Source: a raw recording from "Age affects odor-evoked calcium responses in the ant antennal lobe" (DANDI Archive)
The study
The authors image odour-evoked calcium signals in the antennal lobe of living clonal raider ants (Ooceraea biroi), to ask whether odour coding differs between young, nurse-like ants (about two weeks old) and older, forager-like ants (about two months old). Ants received one of five general odorants, two alarm pheromones or paraffin oil solvent; odours were at 3% or 48%.

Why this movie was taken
It is one recording of that collection, not chosen for what it shows: a 60-day-old worker, right antennal lobe, given 48% ethanol (a general odorant), triggered from 2.4 to 7.4 s. GCaMP6s in Orco-positive olfactory sensory neurons reports calcium in their axons in the glomeruli. Two-photon; up is lateral, right is anterior. Top row: mean of 4 planes 25-70 µm deep; bottom row: mean of 4 planes 85-130 µm deep. Left: fluorescence, contrast fixed separately per row. Right: dF/F against the first 3 volumes (dark grey no change, brighter a rise, black a fall). 40 volumes, 1.21 s apart, 0 to 47.18 s; 0.385 µm per pixel. Aligned in x and y only: depth shifts can cause flicker or lobe-wide mottling, and bleaching slow dimming. Glomeruli outside these planes are missed.

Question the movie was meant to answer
Does calcium in the antennal lobe change around the ethanol stimulus and, if so, where, when and in which direction?

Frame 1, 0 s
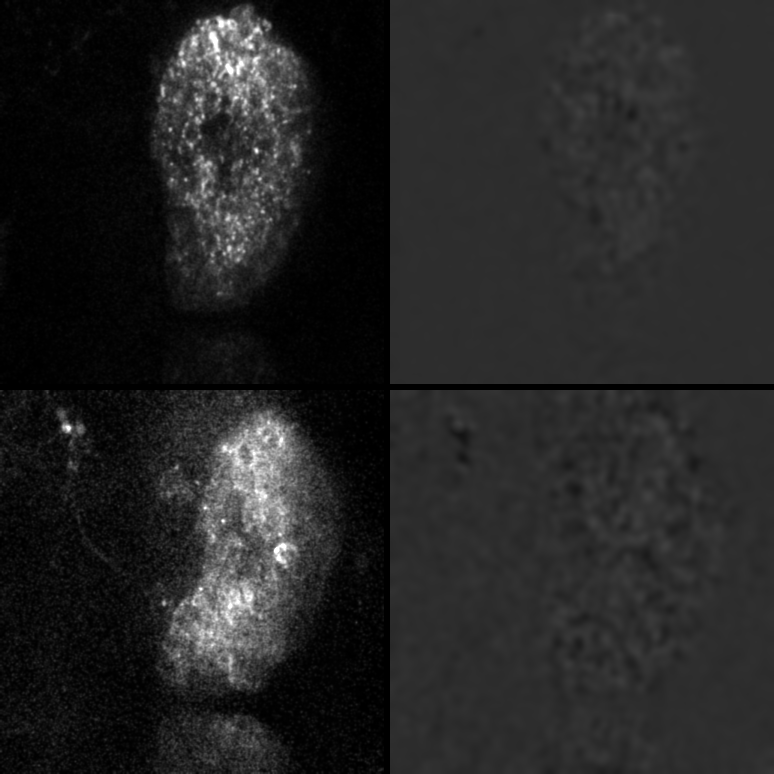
The right antennal lobe, the ant's first olfactory relay, is at rest before the odour. Sensory neurons in the antenna generally express one odorant receptor with the co-receptor Orco, forming an odour-gated cation channel, and in ants neurons sharing a receptor are thought to converge on one of roughly 500 glomeruli. There their axons drive projection neurons and local interneurons. Spikes reaching the terminals open calcium channels, so GCaMP6s here reports sensory input, not the lobe's output. Ethanol at 48%, triggered from 2.4 s, will test which glomeruli, if any, are recruited in this forager-aged worker.

Resting GCaMP6s fluorescence outlines densely packed axon terminals: a speckled rind around a dim core in the shallower planes, and ring-like glomerular rims in the deeper ones, where one small ring near mid-lobe is especially bright. That brightness may reflect expression or axon density as much as calcium. Medially, across a dark gap, dim labelled tissue is probably the edge of the opposite lobe. The posterolateral bright spots with a fine process are of uncertain identity, since Orco neurons' cell bodies lie in the antenna.

The dF/F shows only fine mottling and no coherent glomerular rise, as expected for a volume that itself contributes to the baseline.

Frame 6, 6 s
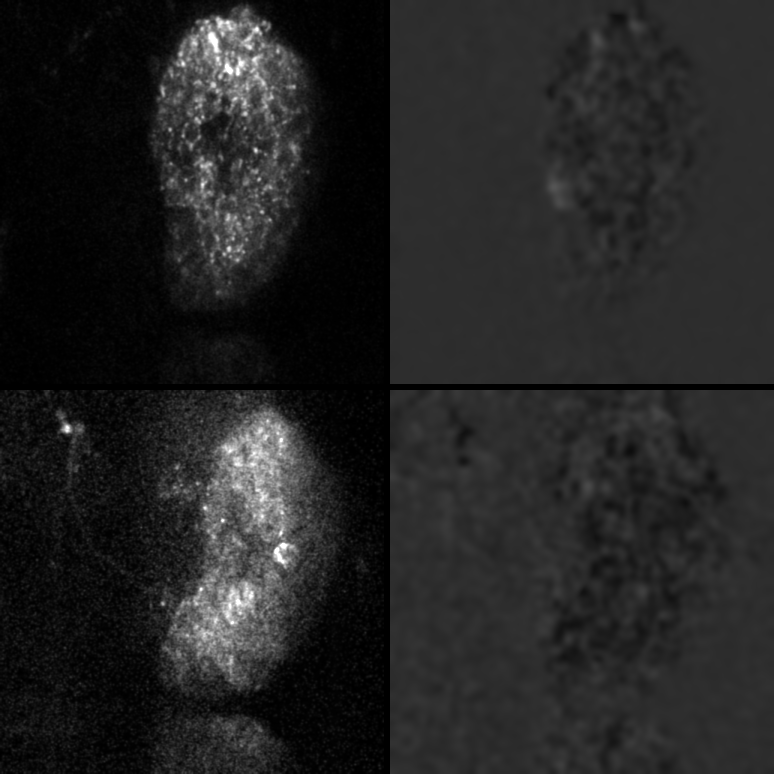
Calcium has begun to rise in two small groups of sensory axon terminals, the first candidate response to ethanol. In the posterolateral part of the shallower planes, a faint, diffuse patch reaches about 10% dF/F at 4 s and is still present at 5 s. At 5 s a stronger, glomerulus-sized patch (about 18%) appears at the posterior margin, about midway along the lobe, and is still raised at 6 s. Neither was there before the trigger. The likely cause is ethanol opening receptor-Orco channels in a few neuron types, whose spikes then bring calcium into their terminals; odour travel and slow GCaMP6s could account for the lag. By 6 s a thin streak near the lobe's lateral tip, toward the first patch, also gains about 10%, and could be axons leading toward it.

Most of the lobe shows no such gain. The deeper planes dim by a few per cent from 4 s onward, which could in principle reflect receptor inhibition or presynaptic GABA. However, the opposite lobe and the shallower planes also begin to dim, while the axon texture stays matched to the earlier volumes, so bleaching is the more likely explanation.

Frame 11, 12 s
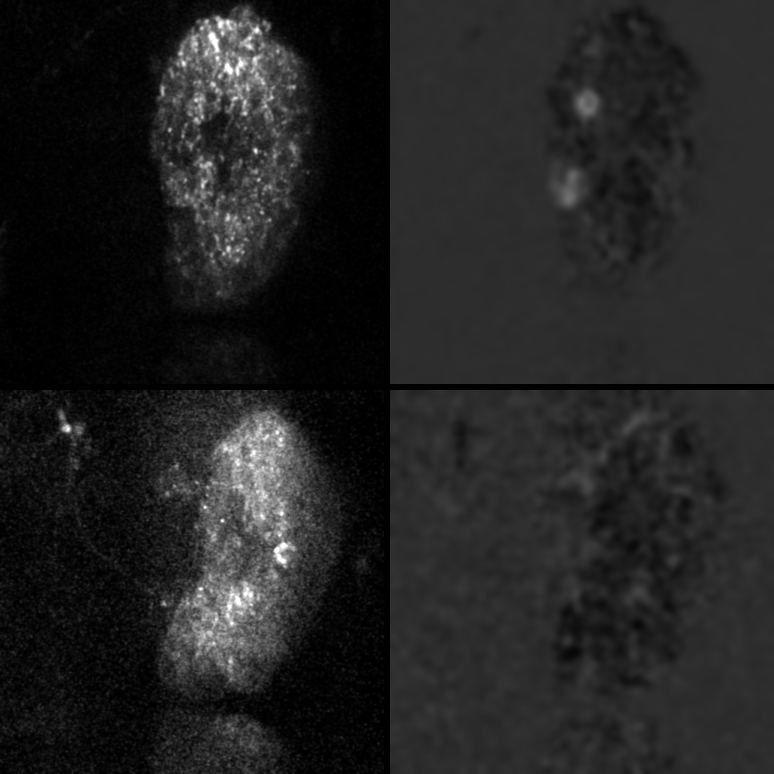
Ethanol has now strongly recruited sensory axons at both early sites, so the candidate responses are probably real. Most of the gain comes between about 7 and 10 s, around the end of the trigger. The lateral patch condenses into a compact focus, from about 16% dF/F at 7 s to about 50% near 10 s. Its ring outline fits Orco terminals packed in a glomerulus's outer shell around a core with fewer of them. The posterior patch reaches about 35% at 10-11 s; its early part lies at the very margin, while neighbouring parts just anterior to it begin near 8 s. It therefore probably covers more than one glomerulus, with receptors of different sensitivity or neurons that build up firing at different rates.

Both sites stay raised at 12 s, almost 5 s after the trigger ends. Slow GCaMP6s decay probably contributes, but lingering ethanol or continued firing is likely too. The streak near the lateral tip also stays about 10% above the rest of the lobe.

In the deeper planes, a small spot lying almost beneath the lateral focus peaks with it near 10 s, at about 25%. It could be the same glomerulus reaching deeper, its axons, or a neighbour. Elsewhere these planes only dim, without glomerular outlines, and the opposite lobe dims too, which favours bleaching over widespread inhibition.

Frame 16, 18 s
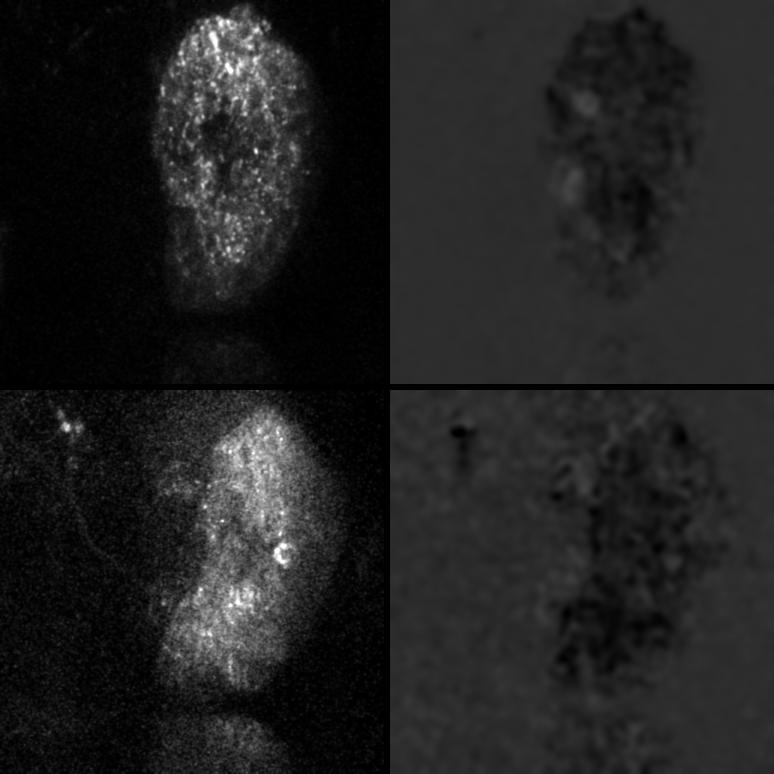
The sensory axons are now clearing their ethanol-evoked calcium, and the response stays confined to the sites already recruited. Both shallow foci fade in position without spreading, but not at the same pace. Measured against the rest of the lobe, the lateral focus has lost about half of its peak by 14-16 s and keeps its ring outline as it weakens, while the posterior patch peaks slightly later and falls more slowly, still holding about half of its peak at 18 s. As firing falls, through odour clearance and perhaps receptor adaptation, calcium entry slows, and terminal pumps and exchangers presumably remove what remains. The different rates suggest that the receptor types differ in how they adapt or release the odour.

Both remain raised at 18 s, more than 10 s after the trigger ended. That seems too long for GCaMP6s decay alone, so lingering ethanol or residual firing probably contributes; in flies too, calcium in sensory axons can outlast the odour [PMC5960692].

In the deeper planes, the small spot beneath the lateral focus has weakened. The dimming deepens, particularly in the medial half, still without glomerular outlines. The posterolateral process and the opposite lobe also read low, so bleaching remains likelier than inhibition, though these frames cannot exclude a weak suppressive component.

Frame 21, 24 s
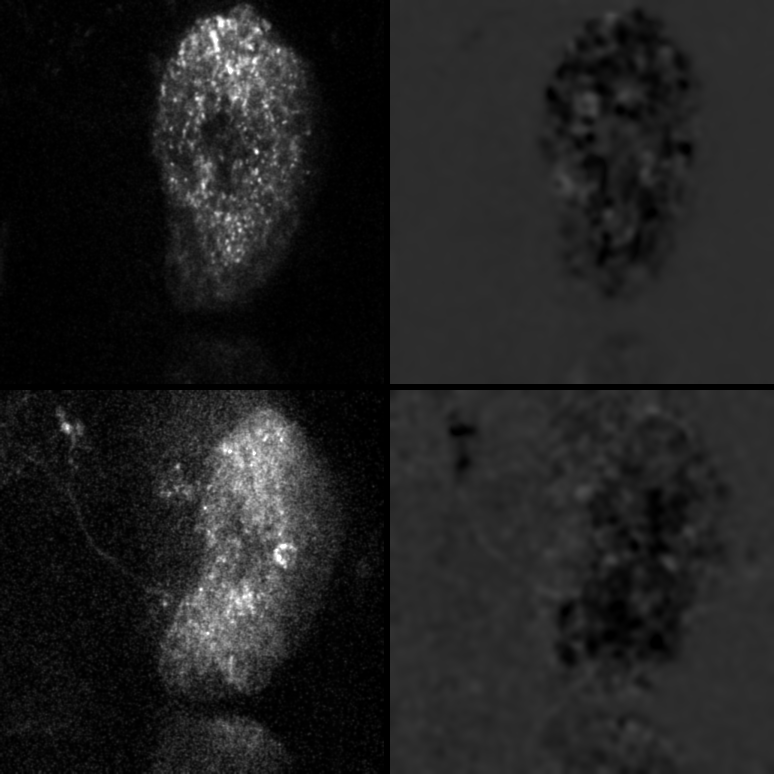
The sensory terminals continue to recover slowly, and no further glomeruli have clearly joined the response. Both shallow foci stay in place and remain visible through 24 s. Their own fluorescence is now close to where it started, but the lobe around them has dimmed by about 10%, so if that dimming is bleaching, both still carry a residue of about 15%. This is roughly a third of the lateral focus's peak and up to half of the posterior patch's, whose value is less certain because the lobe's edge dims less. So late a tail still points to residual ethanol or firing rather than to the indicator alone.

The abruptly coarser light-dark speckle across the shallower planes at 24 s follows no glomerulus and is probably a small depth shift. In the deeper planes, the fine process comes into view almost to the lobe's posterior edge, so slight movement contributes there too. The medial dimming persists, with bleaching likely the main cause; inhibition remains unproven.

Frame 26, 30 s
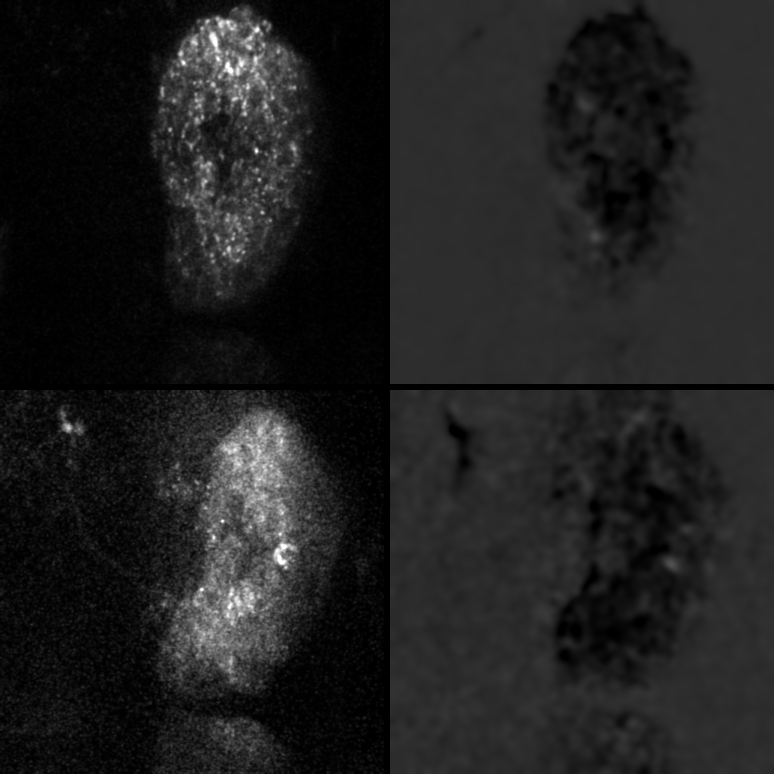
The sensory terminals approach rest, and the two main ethanol-responsive sites fade at about the same time. The lateral focus loses its ring outline after about 25 s and shrinks to a small speck by 30 s. The posterior patch is still faintly visible at 25-29 s and no longer stands out at 30 s. Neither site clearly outlasts the other. With little calcium now entering, pumps and exchangers have presumably cleared most of the load, about 20 s after the trigger ended. The end point is blurred because the whole shallow lobe is darkening, probably by bleaching, so a small residual signal could be hidden.

Medial to the posterior patch, a tiny spot comes and goes from about 25 s. It is too weak and intermittent so far to call activity.

The deeper planes still show no new glomerular response. The posterior process is clear at 27 s and fainter at 30 s, and the fine texture departs briefly from its usual pattern near 27-28 s, so some tissue movement is present. The broad medial dimming persists without recovering as the odour response fades, which favours bleaching and drift over odour-driven inhibition.

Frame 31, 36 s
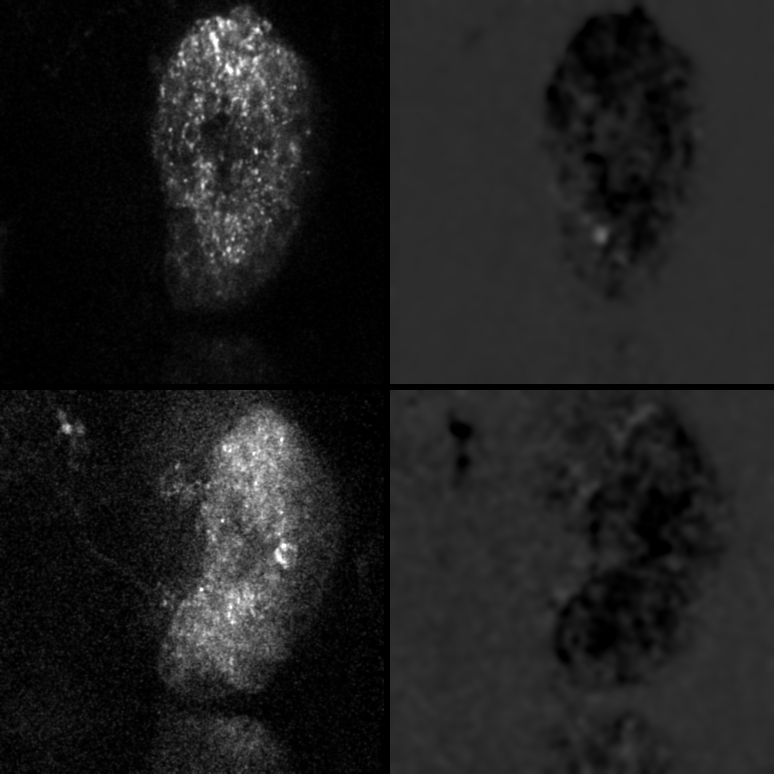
The two ethanol-responsive sites stay near rest, but a third small group of sensory terminals may now be gaining calcium. In the medial, posterior part of the shallower planes, a compact spot that was faint and intermittent until 30 s strengthens abruptly at 33 s to about 20% dF/F, reaches nearly 30% at 34 s and is still raised at 36 s, while its surroundings stay dark. It lies about 20 µm from the posterior focus, so it is not that response returning, and at roughly 6 µm across it is smaller than the lateral focus was.

A start more than 20 s after the trigger ended makes direct recruitment by ethanol unlikely. Spontaneous firing in one receptor type is possible, as is release from suppression, though no sustained earlier dip was seen there. The axon texture elsewhere in the shallower planes stays matched to earlier volumes, so a lobe-wide depth shift does not explain the spot, but a single bright axon moving locally could look the same.

The deeper planes still show no new glomerular response. Their mottling rearranges between volumes, and the posterolateral process shows a paired light and dark edge at 34 s, which points to slight movement. The medial dimming again fails to recover, consistent with bleaching and drift.

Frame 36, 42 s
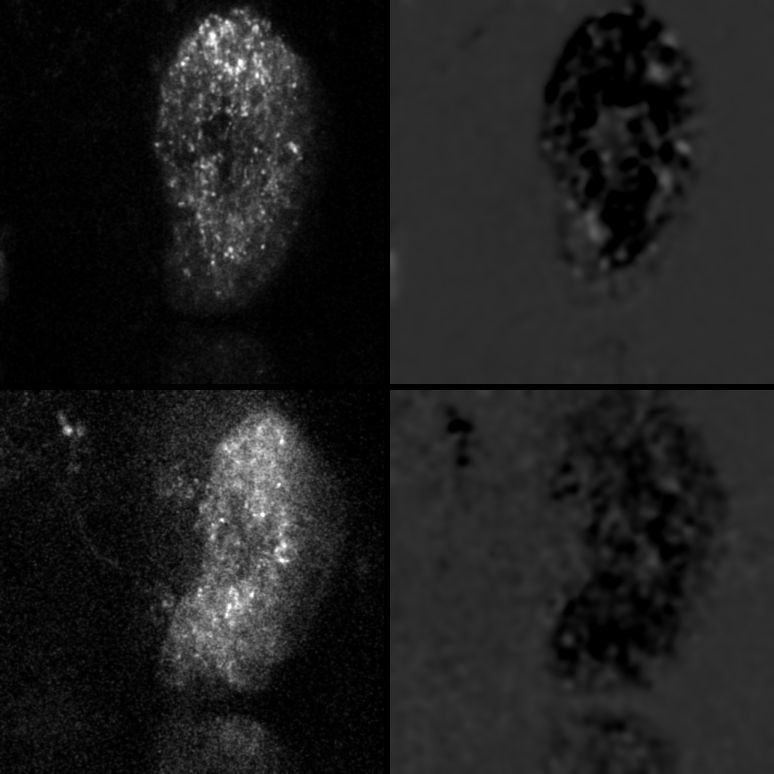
The antennal lobe itself has probably moved in depth, so the changes here say little about sensory calcium. Between 38 and 39 s, dF/F in the shallower planes switches within one volume to coarse dark blotches around a paler core, with light patches along the posteromedial and anterior margins, and this pattern is strongest at 42 s. The axon terminals also change arrangement in raw fluorescence, with a bright cluster appearing at the anterior margin. Different axons entering and leaving the sampled planes explain that better than many receptor types gaining and losing firing together more than 30 s after the trigger ended.

The late medial spot is still about 20% above baseline at 38-41 s, now joined by a broader, elongated patch beside it that appears in the same volume as the shift. Movement can evidently create such patches here. The spot itself came before this shift, so spontaneous firing remains possible but unproven. A patch near the posterior ethanol site brightens at 38 s only, as the texture is already changing, so it is not a convincing return of the response; the lateral focus does not return.

In the deeper planes, the bright ring fragments by 42 s, also fitting movement, and the dimming persists without glomerular outlines.

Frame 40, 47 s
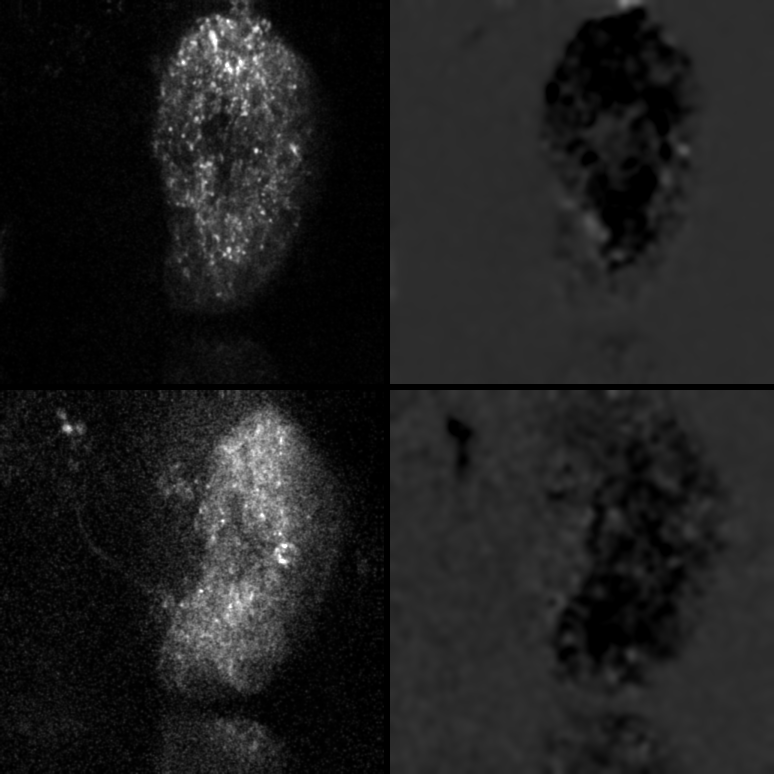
The antennal lobe ends the recording with no new sensory response, and neither ethanol-responsive group of terminals reactivates. In the shallower planes, the coarse dark pattern around a paler core softens by 44 s but stays to the end. The posteromedial patch shrinks to a small remnant without becoming a glomerular ring. Labelled tissue brightens just beyond the lobe's lateral tip from about 45 s in both fluorescence and dF/F, probably axons carried into these planes. In the deeper planes, the ring that had fragmented is largely whole again by 46-47 s, as a glomerulus moving through focus would look, while the medial dimming persists.

Taken together, calcium rose after the 48% ethanol trigger in sensory axons at two main shallow sites, the lateral one faintly from 4 s and the posterior one from 5 s. Most of the gain came between 7 and 10 s, with a small spot beneath the lateral site in the deeper planes and a weak streak near the lateral tip. The signal then faded over some 20 s. Such a sparse input suggests that few Orco receptor types respond to ethanol, though glomeruli outside these planes could have been missed. The late medial rise remains unexplained, and inhibition is not demonstrated: the lobes dim together by nearly a fifth, as bleaching would cause.

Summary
In this ant's antennal lobe, the terminals of Orco-positive sensory neurons carry odour input into glomeruli, where it passes to projection neurons and local interneurons that are not labelled here. GCaMP6s therefore reports the lobe's input. The terminals were at rest at 0 s. After the ethanol trigger (2.4-7.4 s), calcium rose at two main shallow sites: a lateral one, faint at about 4 s, and the posterior margin from about 5 s. Most of the gain came between 7 and 10 s, when the lateral site became a ring-shaped focus (about 50% dF/F) and the posterior patch, probably more than one glomerulus, reached about 35%. A small spot beneath the lateral focus in the deeper planes peaked with it, and a weak streak near the lateral tip rose by about 10%. Ethanol probably opened receptor-Orco channels in a few neuron types, and their spikes brought calcium into the terminals. The lateral focus lost half its height by 14-16 s, the posterior patch more slowly, and both were hard to follow by 30 s, presumably as firing fell and pumps cleared calcium. A small medial spot rose at about 33 s. Coarse shallow changes from 39 s look like a depth shift, and the slow dimming shared by both lobes looks mostly like bleaching.

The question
The movie answers the question partly. Calcium rises after ethanol at two sites in the shallower planes, from 4-5 s, and at one small spot below the lateral site. The 10-12 s frames show them best, and the fade runs from about 12 to 30 s. The timing and stable positions make an odour response likely, but one trial without a solvent control cannot separate ethanol from airflow. In another 48% ethanol recording from the same ant neither strong focus reappears; only a weak, diffuse rise near the lateral tip, where this movie shows its streak, is seen again from 5 s. The strong foci are therefore not shown to be a reproducible ethanol response. No decrease can be assigned to ethanol: the dimming lacks glomerular outlines, deepens through 47 s without recovering, and is shared by the opposite lobe. The deeper planes can show strong responses, as they do to 3-hexanone in the same ant, so their near silence here is informative, but weak responses or glomeruli outside these planes could be missed.

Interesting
First, the response builds in two steps: a weak rise at 4-6 s, then a steep one at 7-10 s, around the end of the trigger, with parts of the posterior patch joining at different times. Slow odour delivery, receptor sensitivity or firing build-up could each cause this. I am fairly sure of the sequence and less sure of the cause. Repeated trials at both doses, faster imaging and a solvent control would test it.

Second, both responses outlast the trigger by more than 10 s. I am fairly sure of the persistence. The 3-hexanone response in the same ant lasts even longer, so a long tail is not peculiar to ethanol. Lingering odour, continued firing and slow calcium clearance could each contribute; a photoionisation detector at the antenna, with recordings from sensory neurons, would separate them.

Third, a compact medial spot strengthens at about 33 s, long after the odour, and is clear at 34-36 s, before the lobe-wide shift at 39 s. It could be spontaneous firing, release from suppression, or an axon drifting locally into focus; confidence in a neural origin is low to moderate. Odour-free recordings, denser depth sampling and a calcium-insensitive reference fluorophore would distinguish activity from movement, and blocking GABA receptors would test release from suppression.

